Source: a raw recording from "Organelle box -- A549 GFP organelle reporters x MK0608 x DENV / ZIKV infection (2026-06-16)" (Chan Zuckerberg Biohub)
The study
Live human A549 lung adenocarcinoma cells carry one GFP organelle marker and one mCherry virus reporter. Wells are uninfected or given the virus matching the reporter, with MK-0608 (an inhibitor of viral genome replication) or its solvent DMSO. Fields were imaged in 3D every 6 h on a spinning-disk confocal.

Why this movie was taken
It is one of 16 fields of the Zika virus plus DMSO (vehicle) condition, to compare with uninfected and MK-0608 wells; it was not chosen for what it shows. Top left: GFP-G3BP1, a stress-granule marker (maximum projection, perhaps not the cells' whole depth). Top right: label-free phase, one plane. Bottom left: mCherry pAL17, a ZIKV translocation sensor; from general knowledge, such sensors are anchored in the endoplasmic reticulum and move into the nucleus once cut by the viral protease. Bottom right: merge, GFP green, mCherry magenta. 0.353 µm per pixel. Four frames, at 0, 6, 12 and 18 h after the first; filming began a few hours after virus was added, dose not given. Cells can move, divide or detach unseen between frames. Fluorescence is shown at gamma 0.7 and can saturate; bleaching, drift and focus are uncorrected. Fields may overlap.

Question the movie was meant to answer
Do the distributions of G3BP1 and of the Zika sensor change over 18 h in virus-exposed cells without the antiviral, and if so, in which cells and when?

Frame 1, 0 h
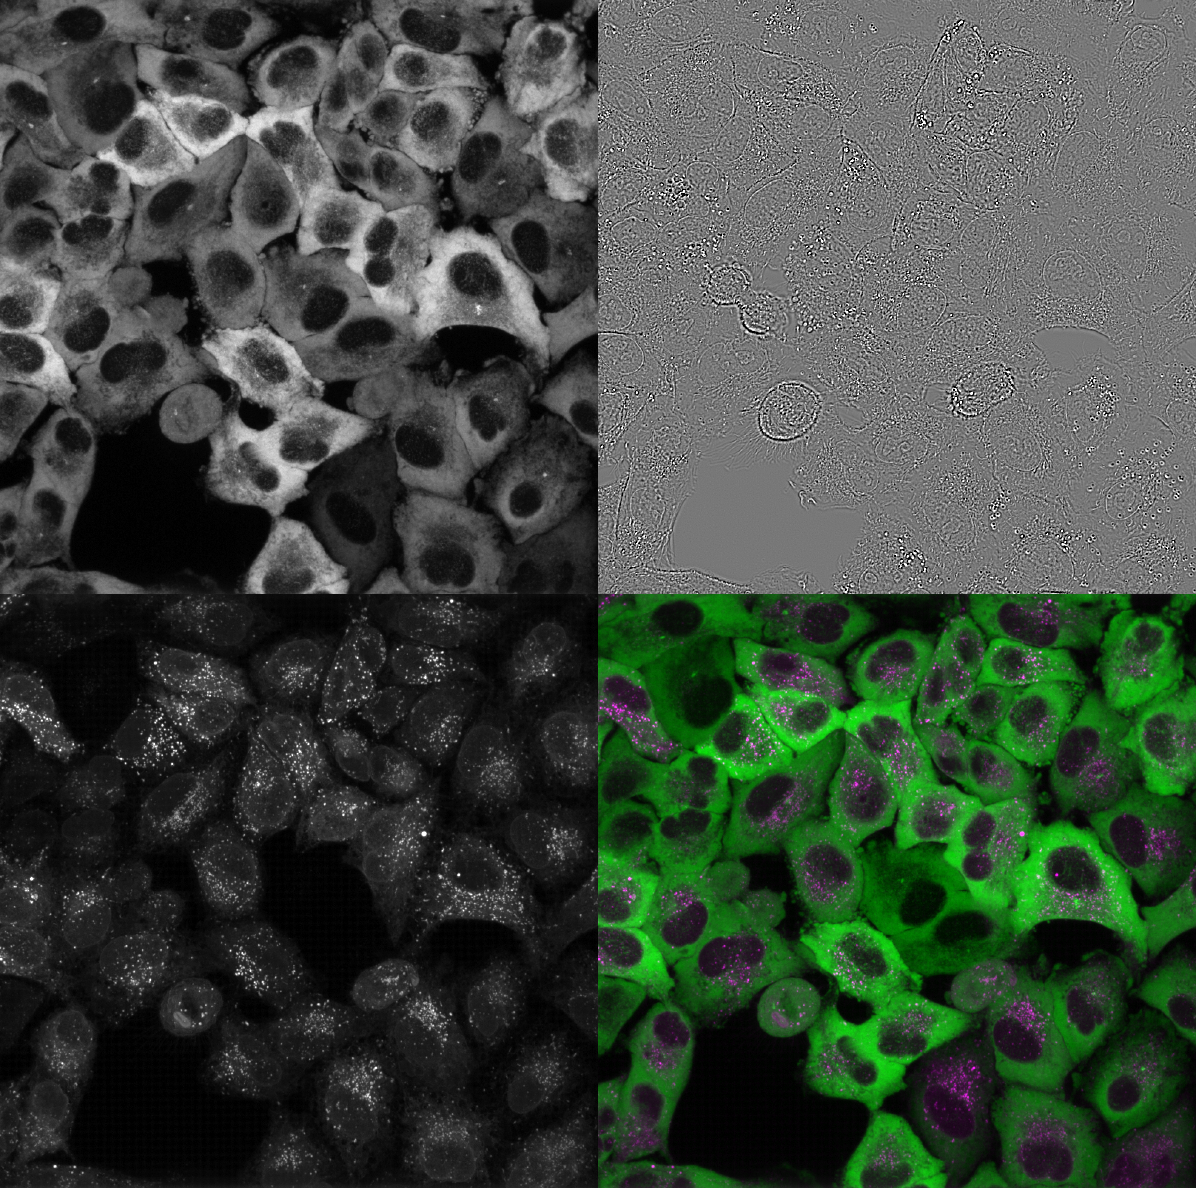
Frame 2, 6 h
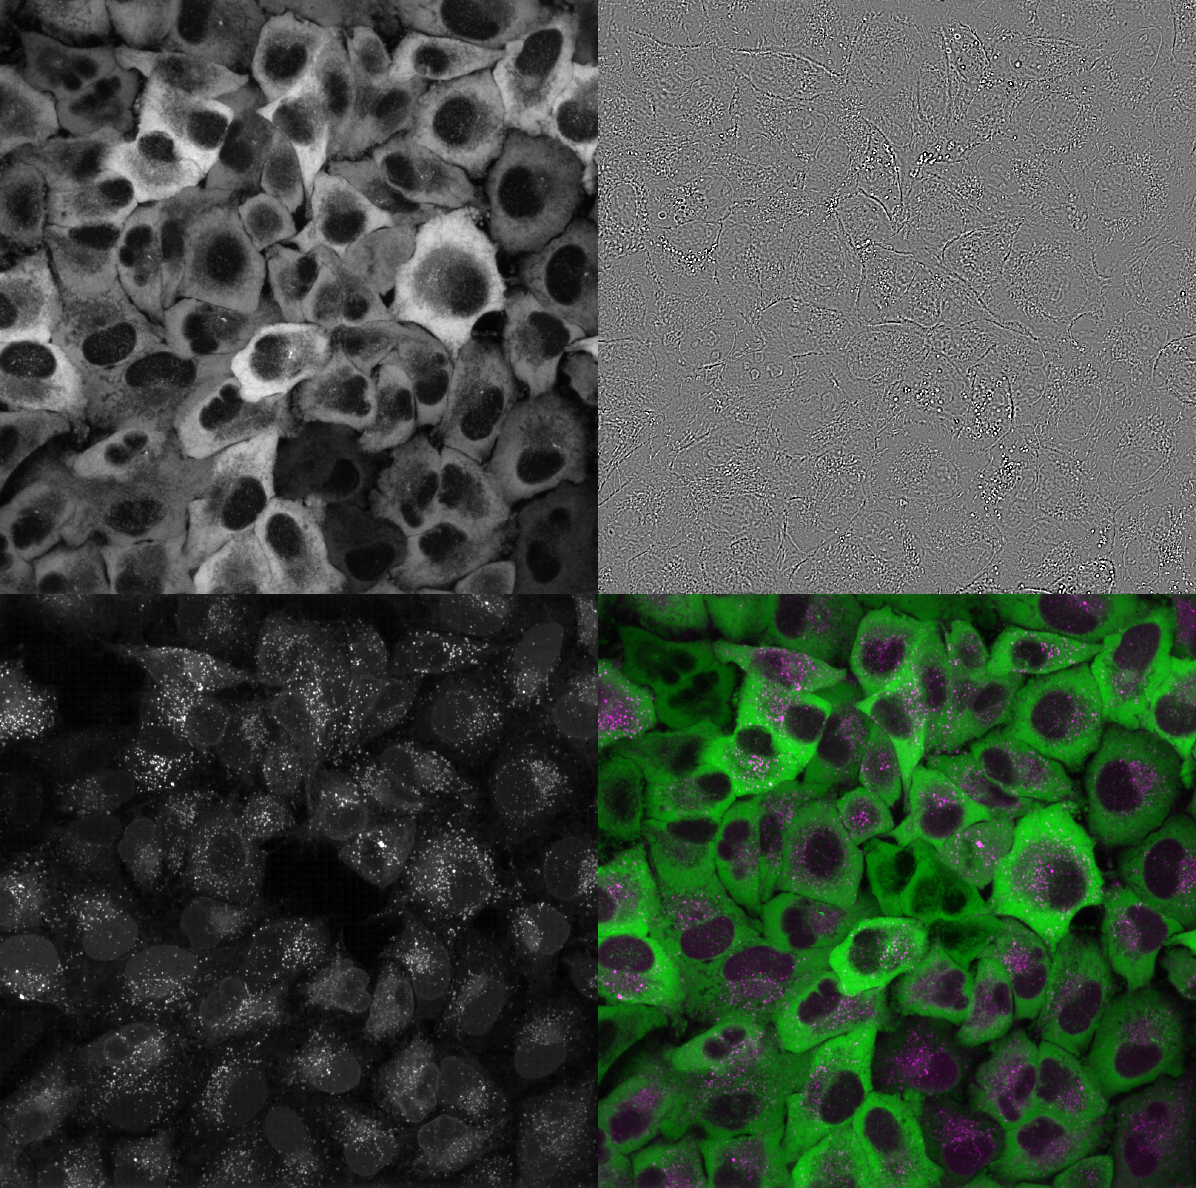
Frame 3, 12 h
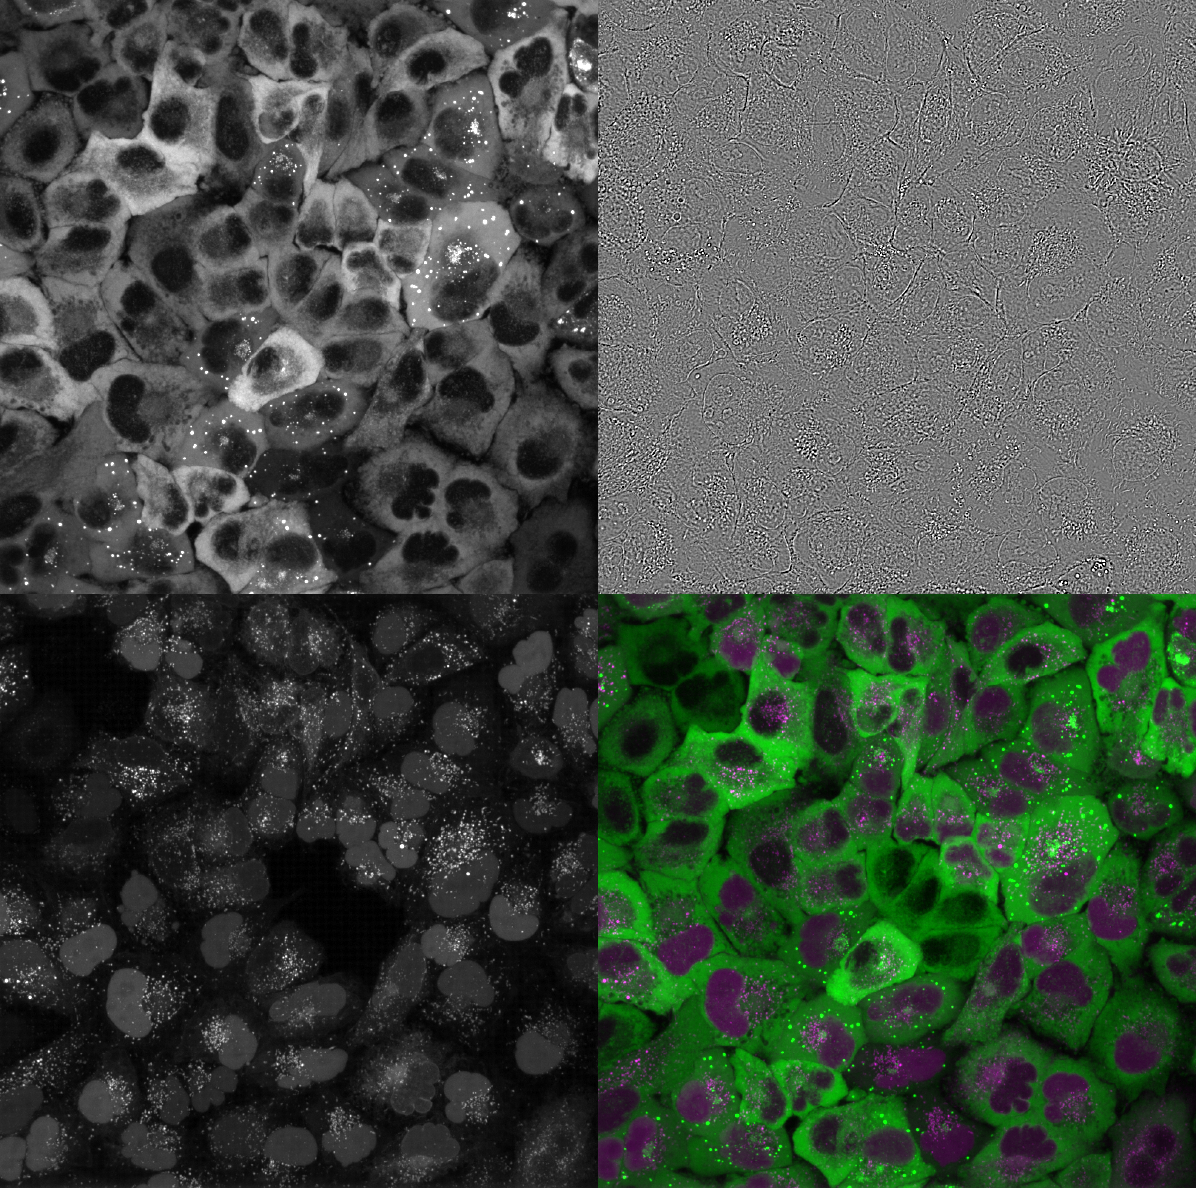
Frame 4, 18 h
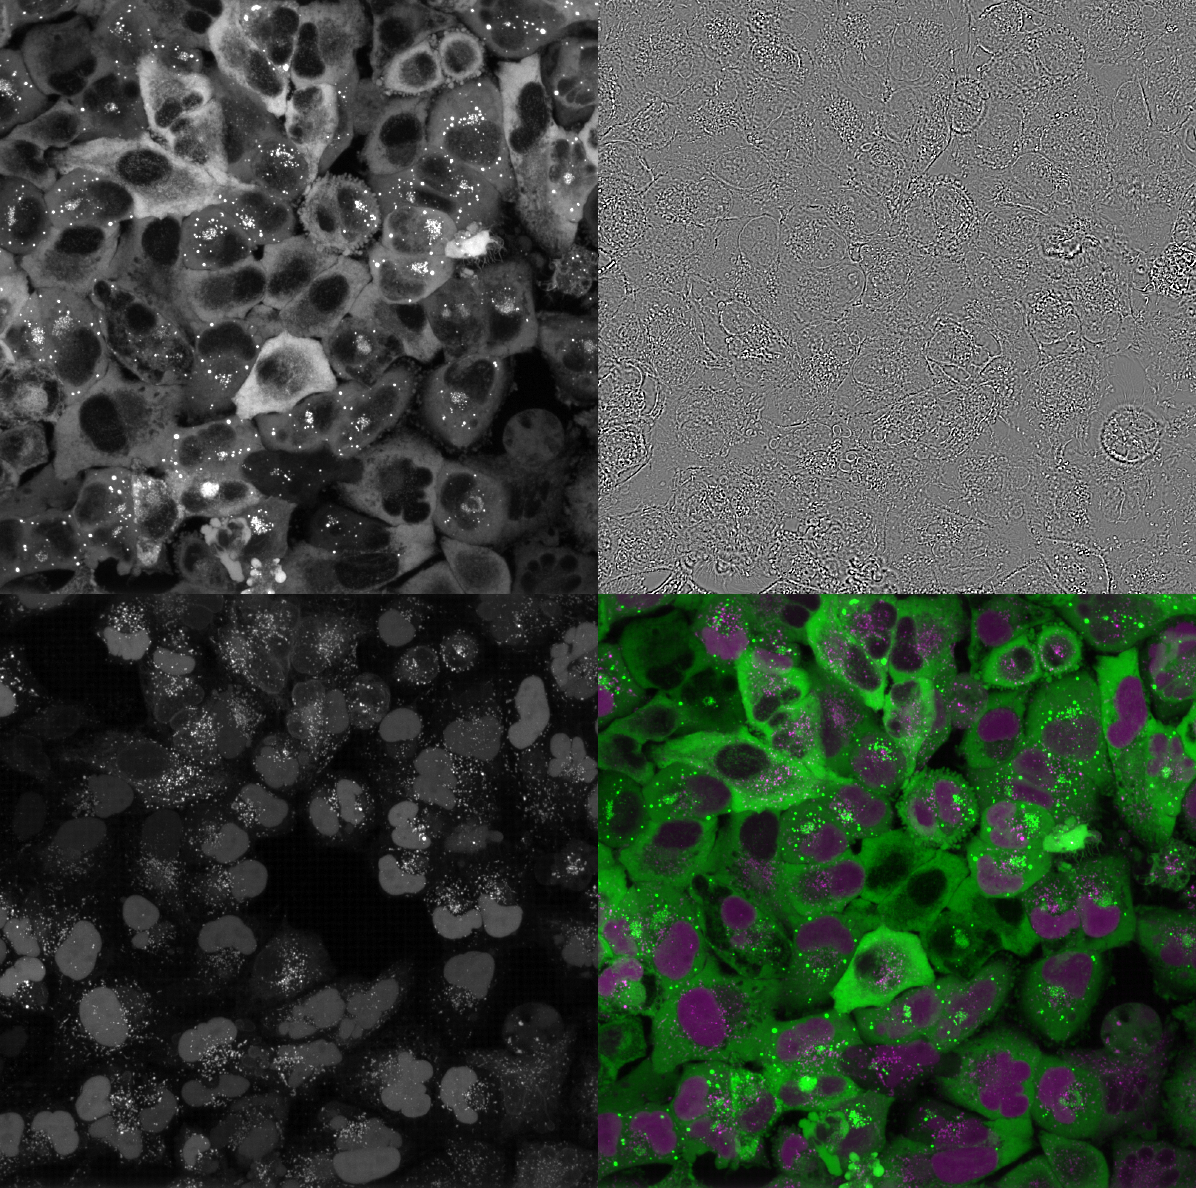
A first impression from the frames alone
Round G3BP1 bodies lie in outer cytoplasm while finer foci crowd beside the nucleus. The two-part pattern repeats in many cells, so it is unlikely to be a single-cell oddity. It suggests two kinds of assembly, or one kind sorted by the layout of an infected cell: a replication-rich ER zone near the nucleus and freer cytosol outside it. Peripheral bodies could be stress granules or RNase L-dependent bodies, and inner foci could be G3BP1 at viral RNA. The images do not identify either composition.

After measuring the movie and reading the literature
Zika-exposed cells gather G3BP1 specks beside nucleus
In many cells of one well exposed to Zika virus without the antiviral, the stress-granule protein G3BP1 forms scattered bright dots and also a tight crowd of specks beside the nucleus, and in 9 of 10 cells followed the specks became brighter over six hours, but nothing shows that the two are different structures.

The claim that fails comes first: the images do not establish larger bodies outside and finer ones inside as two size classes. A loose detector favours larger outer bodies (10 of 13 cells at 12 h) but counts texture; clean detectors show no difference (4 of 6 cells at 12 h, 8 of 14 at 18 h) or the reverse (outer larger in 3 of 22). Crowding inflates inner size, and clean detectors drop dim inner specks, so size is unresolved. Distributions were mostly continuous; two intensity classes were preferred in 2 of 7 frames in one analysis.

What is seen is a layout. In 14 marked cells at 12 h and 24 at 18 h, round bright G3BP1 bodies are scattered through the cytoplasm while a compact crowd of specks lies against the nucleus. It recurs in three of three sister fields, all from one well. I did not count granule-bearing cells without a crowd. Crowding follows the density of sensor puncta in 8 of 8 infected 12-18 h frames (rho 0.28-0.57) but not in early or control frames (-0.43 to 0.12). Specks and puncta do not coincide individually, which argues against bleed-through. A maximum projection through thick perinuclear cytoplasm could pile up both channels, so it may account for part or, less likely, all of the crowding; the 3D stack is needed.

Inner specks brightened from 12 to 18 h in 9 of 10 matched cells. At 12 h the brightest outer bodies were brighter in 9 of 10, though that comparison favours the zone with more bodies and outer bodies saturate. Both sets appear within the same six-hour interval, so no order was seen.

The uninfected field shows only one or a few juxtanuclear specks per cell. About six granule-bearing MK-0608 cells lacked an obvious crowd, but counts overlap and timing is unmatched, so dependence on replication is untested.

I infer, slightly below even odds, one broad kind of antiviral condensate arranged by cell layout. A distinct G3BP1 assembly at the replication zone remains possible: G3BP1 co-fractionated with ZIKV replication complexes in Huh7 (PMC6613768) but was not enriched in replication organelles of RNase L-deficient A549 (PMC10830107, the nearest paper). Round bodies could be RNase L-dependent bodies (PMC7008361). Composition is untested. The record has no paper. I found no report of the paired layout or the inner brightening in what I could read; published images could not be viewed.

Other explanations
1) Two different assemblies, peripheral SG/RLB and inner G3BP1 at a replication or assembly zone (about 22%). For: perinuclear zone, later brightening, no obvious crowd in about 6 MK-0608 cells; G3BP1 co-fractionates with ZIKV replication complexes and colocalises with E in Huh7 (PMC6613768). Against: sizes continuous; G3BP1 not enriched in ZIKV replication organelles in RNase L-KO A549 (PMC10830107); no replication marker here; MK-0608 cells became granular later, so time since onset is not matched. 
2) Growth of a pre-existing centrosomal/Golgi-type speck, or lysosomal-autophagic capture (about 15%). For: uninfected cells have one or a few juxtanuclear specks; inner foci lie among mCherry puncta. Against: specks are few there; no focus-to-focus coincidence. 
3) Maximum projection through thicker perinuclear cytoplasm (about 15%). It can pile up foci of both channels, so the mCherry correlation does not exclude it. Against: crowds are compact and off-centre, not spread over the whole perinuclear area; uninfected cells have similar shape without crowds, but also without many foci. Needs the 3D stack. 
4) Bleed-through, drift, focus or bleaching (about 3%). Bleed-through opposed by shift control; a focus contribution to the 12-18 h brightening was not separately tested.

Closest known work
NEAREST: PMC10830107 (opened in passages): ZIKV- and WNV-infected RNase L-KO A549; 10% of ZIKV-infected cells have G3BP1/PABPC1 SGs at 24 h, viral RNA depleted from SGs, G3BP1 not enriched in replication organelles. Same virus and parent cell line; differs in RNase L status and fixed cells. Its Fig. 6 caption describes G3BP1/viral RNA images that might show a similar layout; not seen. Left as new: the paired layout in one cell and inner brightening over 6 h, live. 
PMC6613768 (opened in passages): Huh7; about 10% of ZIKV cells with SGs; G3BP1 in replication-complex fractions and colocalised with E. No paired layout or live imaging in the passages read. 
PMC7008361 (opened in passages): A549/U-2 OS with poly(I:C); RLBs small, round, distinct from SGs. No virus. 
PMC13336449 (opened in passages): ZIKV sfRNA partitions between P-bodies and RLBs in A549; not two G3BP1 zones. 
PMC11234502 (review, opened in passages): SG, RLB, VARC, dRIF; ZIKV sfRNA in RLBs. 
PMC12282152 (abstract only): an arterivirus recruits G3BP1 to replication sites.

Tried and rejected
Automatic density-peak crowds: missed visible crowds in frame 3, so its size null was not used; its size results went mostly against larger outer bodies (outer larger in 3 of 9 main cells at 18 h; 1 of 8 and 4 of 11 in C_6_9 and C_6_0). Basin-area detector: a top-3 gap of 48-55 vs 10-11 px came from bright cytoplasm edges, discarded. Loose detector: texture. Gaussian sigma fits: limited by saturation. mCherry coincidence: null. MK-0608 crowding: suggestive only, overlapping counts, and untreated cells were chosen for crowds. Not run: fraction of all granule-bearing cells with a crowd; unsaturated brightness control; 3D check (stack not available here).

